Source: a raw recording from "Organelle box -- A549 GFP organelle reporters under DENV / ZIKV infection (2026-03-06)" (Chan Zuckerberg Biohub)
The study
Live A549 human lung adenocarcinoma cells, each well carrying one GFP-tagged organelle marker (MAP4, TOMM70, VPS35, ATG101, ATP1B3 or PEX3), were imaged in 3D every 6 h on a spinning-disk confocal with dengue virus, with Zika virus, or uninfected (two wells).

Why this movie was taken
It is one of 9 Zika fields with the ATP1B3 marker, collected alongside 9 dengue and 18 uninfected fields so that organelles can be compared across conditions. Nobody selected it for what it shows. Left: GFP-tagged ATP1B3, a marker for plasma membrane, as a maximum projection that may not span the whole cell depth; gamma 0.7, fixed contrast, brightest parts can saturate. Right: label-free phase of the same field, one plane, reconstructed from brightfield. Four frames, at 0, 6, 12 and 18 h after the first; filming began a few hours after virus was added, dose not given. 0.353 µm per pixel. No channel reports which cells are infected. Cells can move, divide or detach unseen between frames; bleaching, drift and focus are uncorrected.

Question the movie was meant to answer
In a well given Zika virus, do the distribution and brightness of the ATP1B3 reporter, and the cells' shape, number and arrangement, change or stay the same over 18 h?

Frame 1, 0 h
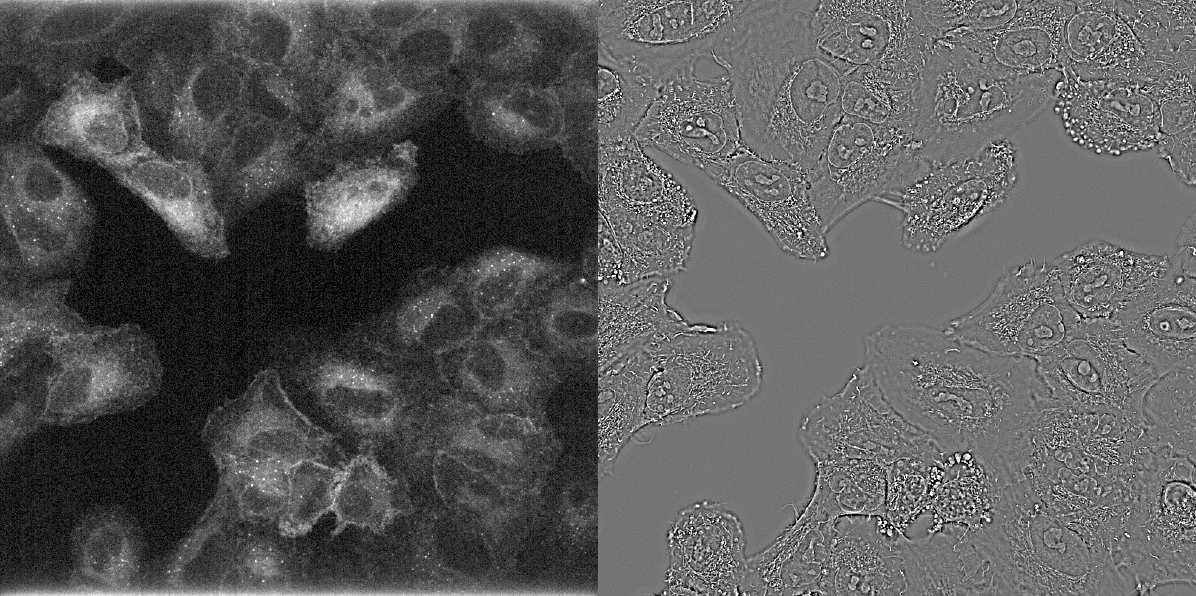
These A549 lung epithelial cells carry GFP on ATP1B3, the β3 subunit of the Na,K-ATPase. Beta subunits fold and gain sugars in the ER, help the catalytic α subunit leave it, and travel with it through the Golgi to the plasma membrane, where the pump exports sodium and imports potassium. Zika virus remodels ER membranes for replication, and its envelope proteins pass through the same secretory route, so the experiment can ask whether infection shifts the reporter between surface and internal pools or alters cell survival and adhesion.

Now, a few hours after virus addition, the cells are mostly well spread, in islands around open substrate, with broad lamellae and nuclei with clear nucleoli. ATP1B3 outlines some borders, most sharply in a small cluster in the lower island, but much of it lies inside: a perinuclear haze and faint nuclear rims, probably ER, and scattered puncta, probably endosomes or transport carriers. Brightness varies between cells; the compact, elongated cells at the gap are brightest, through higher expression or greater thickness. A few cells have beaded or blebbed margins, suggesting stress or retraction, but nothing ties this to Zika. Widespread rounding is absent, so this is the baseline, though not a pre-infection one.

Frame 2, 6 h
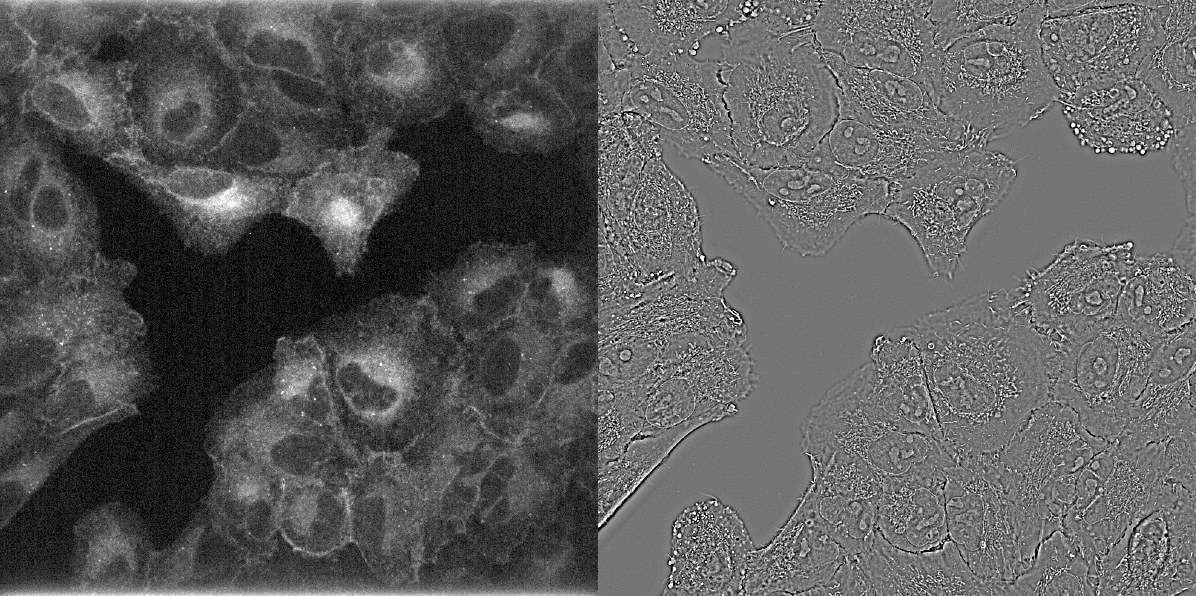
The cells stay adherent and motile while some of them gather ATP1B3 beside the nucleus. The two bright cells at the gap, probably the same pair as before, have spread and now touch. Their reporter, broad at 0 h, is concentrated in a juxtanuclear patch in one and a compact mass next to the nucleus in the other. The blebbed cell at the gap's edge and a cell at the far end of the lower island also show bright juxtanuclear patches. A large lower-island cell holds ATP1B3 in the hollow of a bent nucleus, but that patch and the bend were already there at 0 h, so this cell has only strengthened them.

In other Zika-infected cells, ER massed for replication gathers beside the nucleus, so trapped or slowed β3 is a possible reading. It is a weak one so far: cells in an uninfected field at this hour also carry soft juxtanuclear patches, as ordinary Golgi or perinuclear ER would give.

Scattered puncta are fewer, and they fall in uninfected fields too, so their loss is not a sign of infection. Several cell borders remain labelled, so surface delivery has not collapsed. The blebbed lower cluster is now smoother and flatter, so its rounding was reversible, either as recovery from stress or as daughters respreading after division.

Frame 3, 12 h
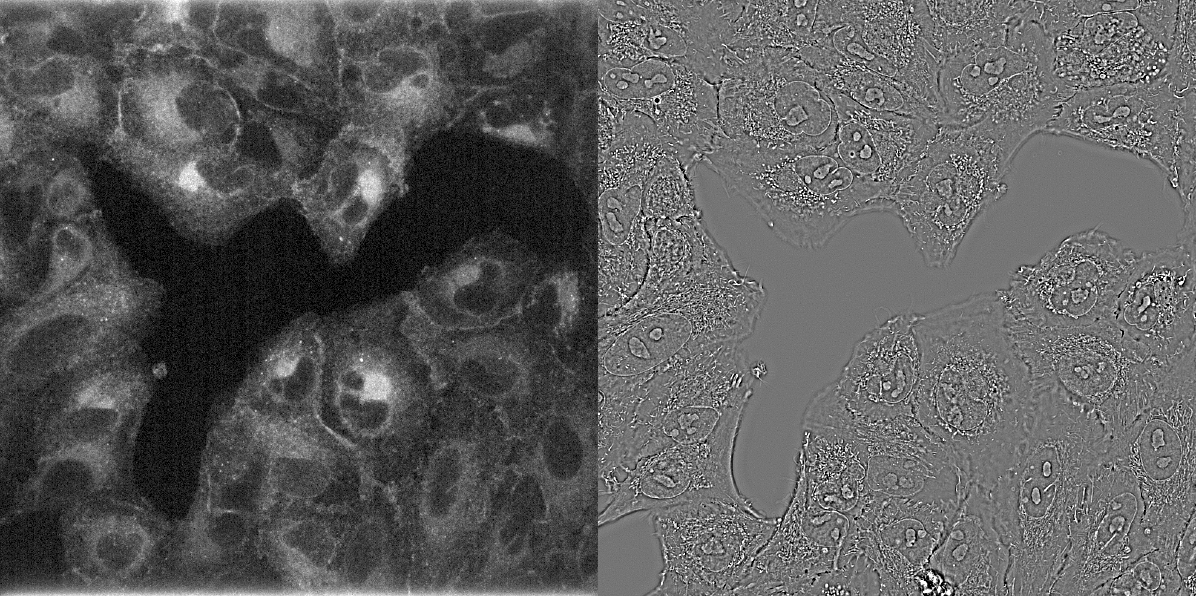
Over these 6 h the cells draw internal ATP1B3 into tighter pools beside the nucleus and rearrange other organelles around them. In both gap cells the broader patches become sharply bounded masses about 10 µm across, not brighter than at 6 h but set against dimmer cytoplasm, so β3 is being concentrated rather than added. The large lower-island cell has a similar mass pressed into its nucleus, which leaves dark lobes around it, and its neighbour and a few cells in other islands show smaller or softer patches.

In phase, the coarse granules and threads, probably mitochondria and vesicles, that filled the cytoplasm beside the gap cells' nuclei have moved out of the mass into a collar round it. A packed compartment that excludes larger organelles and sits against the nucleus is more than blur or thickness. It fits the ER gathered into a Zika replication zone, with β3 probably held there or slowed on its way out. Zika replication compartments form around the centrosome with Golgi at their surface [PMC13517270], so a Golgi or recycling pool could contribute as well as compete.

β3 still marks several borders, so a surface pool persists. Most cells stay flat, and those around the lower-left gap narrow it. The blebbed cell at the gap's edge appears to have flattened, while its neighbour above is now beaded or vesicle-filled; this and a refractile body at the lower edge hint at local stress or death, but not widespread killing.

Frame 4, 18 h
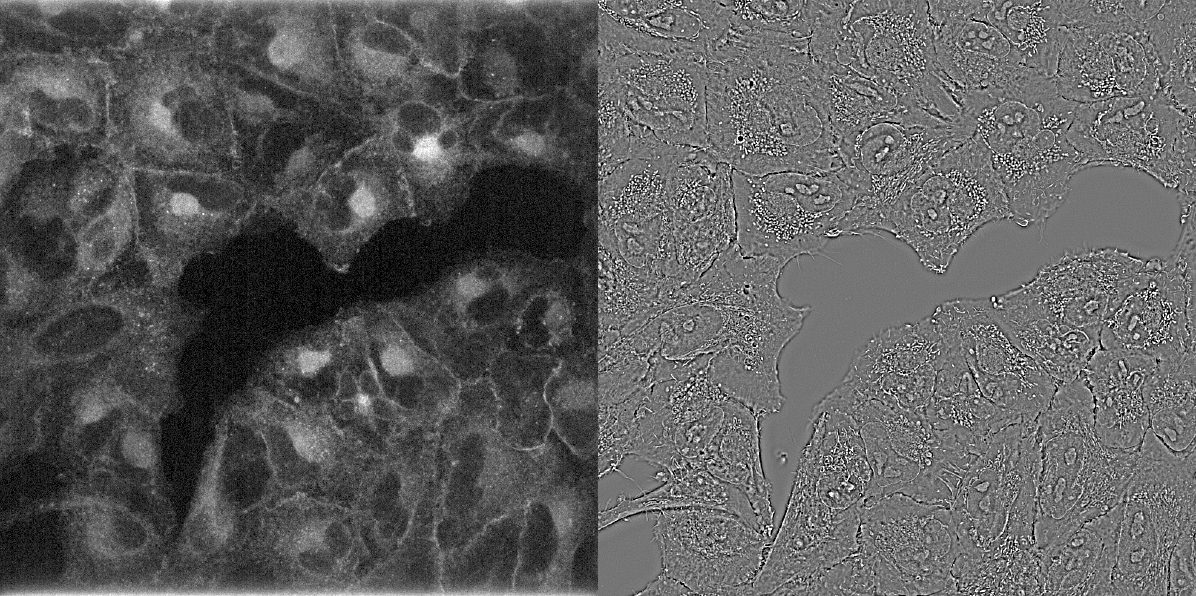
More cells now hold a compact ATP1B3 pool beside the nucleus, about twice as many as at 12 h, while the sheet keeps spreading and its junctions stay labelled. Both gap cells keep their masses, rounder, little changed in size and somewhat dimmer, so this is a stable compartment lasting at least 6 h rather than one that keeps collecting β3. A cell to their upper right has gained a very bright one, and softer patches have appeared across the islands. In the lower island, two cells carry masses, and between them a small focus sits at the centre of petal-like dark lobes, probably a deeply folded or multilobed nucleus.

The organelles keep reorganizing. Round granules, perhaps swollen or fragmented mitochondria or vesicles, form a thick collar around each gap-cell mass, whose core stays almost free of them.

This spread fits Zika replication zones maturing in more cells at different times, with β3 held in gathered ER. In A549 cells, Zika replication vesicles and modified ER cluster on one side of the nucleus, in about 80% of infected cells by 24 h [PMC13288479]. Two uninfected fields at this hour show mostly broad, soft haze and few such pools, which favours infection, though a clustered Golgi or recycling compartment is not excluded.

β3 lines more borders sharply, so the surface pool persists, but uninfected sheets do the same as they close their gaps. A flat cell now occupies the place of the vesicle-filled one, which may have recovered; the refractile body is gone. There is no widespread rounding or loss.

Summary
ATP1B3, the Na,K-ATPase β3 subunit, is made in the ER and travels through the Golgi to the plasma membrane, so its reporter shows both the surface and the secretory route. At 0 h, already a few hours after virus addition, the A549 cells held it mainly as perinuclear haze and puncta, with some labelled borders. By 6 h several cells had gathered it beside the nucleus. By 12 h these pools were compact masses about 10 µm across, set against bent or lobed nuclei, with coarse organelles pushed into a collar around those in the gap cells. By 18 h more cells had them, while the masses in the gap cells persisted.

In other work, Zika gathers ER into a compartment beside the nucleus, built around the centrosome with Golgi at its surface [PMC13517270], and in A549 cells its replication vesicles cluster on one side of the nucleus [PMC13288479]. β3 held there fits this pattern; packed Golgi or recycling endosomes are also possible. Meanwhile the cells flattened, advanced to narrow the gap and kept β3 at many borders, so export and motility were not broadly lost.

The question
The reporter's distribution changed. Pools at least twice as bright as their surroundings numbered about 3, 7, 9 and 19 in the field at 0, 6, 12 and 18 h, by one automated criterion. Average reporter signal over the cells stayed nearly level, and the gap-cell masses peaked at 6 h and then dimmed while their surroundings dimmed more, so this is mainly redistribution, with thickness, focus and bleaching as caveats. Border label persisted and looked sharper in places. Cells became flatter, nuclei more indented and the islands closer together, open substrate falling from about 27% to 14% of the field. There was no widespread rounding or loss; cell number is uncertain because cells cross the field edges and 6 h passes unseen between frames.

Compared with other fields, two more Zika fields develop such pools by 12 to 18 h (10 and 14 at 18 h) and a dengue field does so less strongly (6), whereas two uninfected fields have 1 and 3 at 18 h and mostly show soft haze. One uninfected field had 5 or 6 at 0 and 6 h, so early patches are not specific. Gap closure, sharper borders and fewer puncta occur in uninfected fields too.

The movie answers in part. The late compact pools go with infection, the spreading does not, but a few fields from single wells and no infection label leave the cause in each cell unproven.

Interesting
1. Nuclei bend around the masses at 12 h, and at 18 h petal-like dark lobes surround a small focus. Phase shows nuclear outlines and nucleoli in several lobes, so vacuoles are unlikely there, though the petals themselves are less clear. A packed compartment, or cytoskeleton gathered around it, may deform the nucleus. Some uninfected nuclei are also notched, so I am confident of the indentation, less so of its cause. Stain DNA, lamin, tubulin, NS3 or dsRNA, ER and Golgi, in infected and uninfected cells.

2. Round granules ring the gap-cell masses at 12 and 18 h, while the cores lose the coarse texture that filled the same places at 0 and 6 h. The mass may exclude mitochondria, and these may also fragment, as reported for Zika in retinal epithelial cells [PMC7381349]. Confidence is good for the collar and low for the organelle's identity, since one phase plane cannot name it. Image the TOMM70 cells with an ER dye and stain NS3.

3. Cells with beaded or blebbed margins, in the lower cluster at 0 h and beside the gap at 0 and 6 h, give way to flat, smooth-edged cells there. Uninfected fields have blebbed cells too, so this suggests reversible retraction or respreading after division rather than a viral effect. Confidence is moderate, as identities across gaps are inferred. Image every few minutes with a membrane-integrity dye and mock-treated wells.

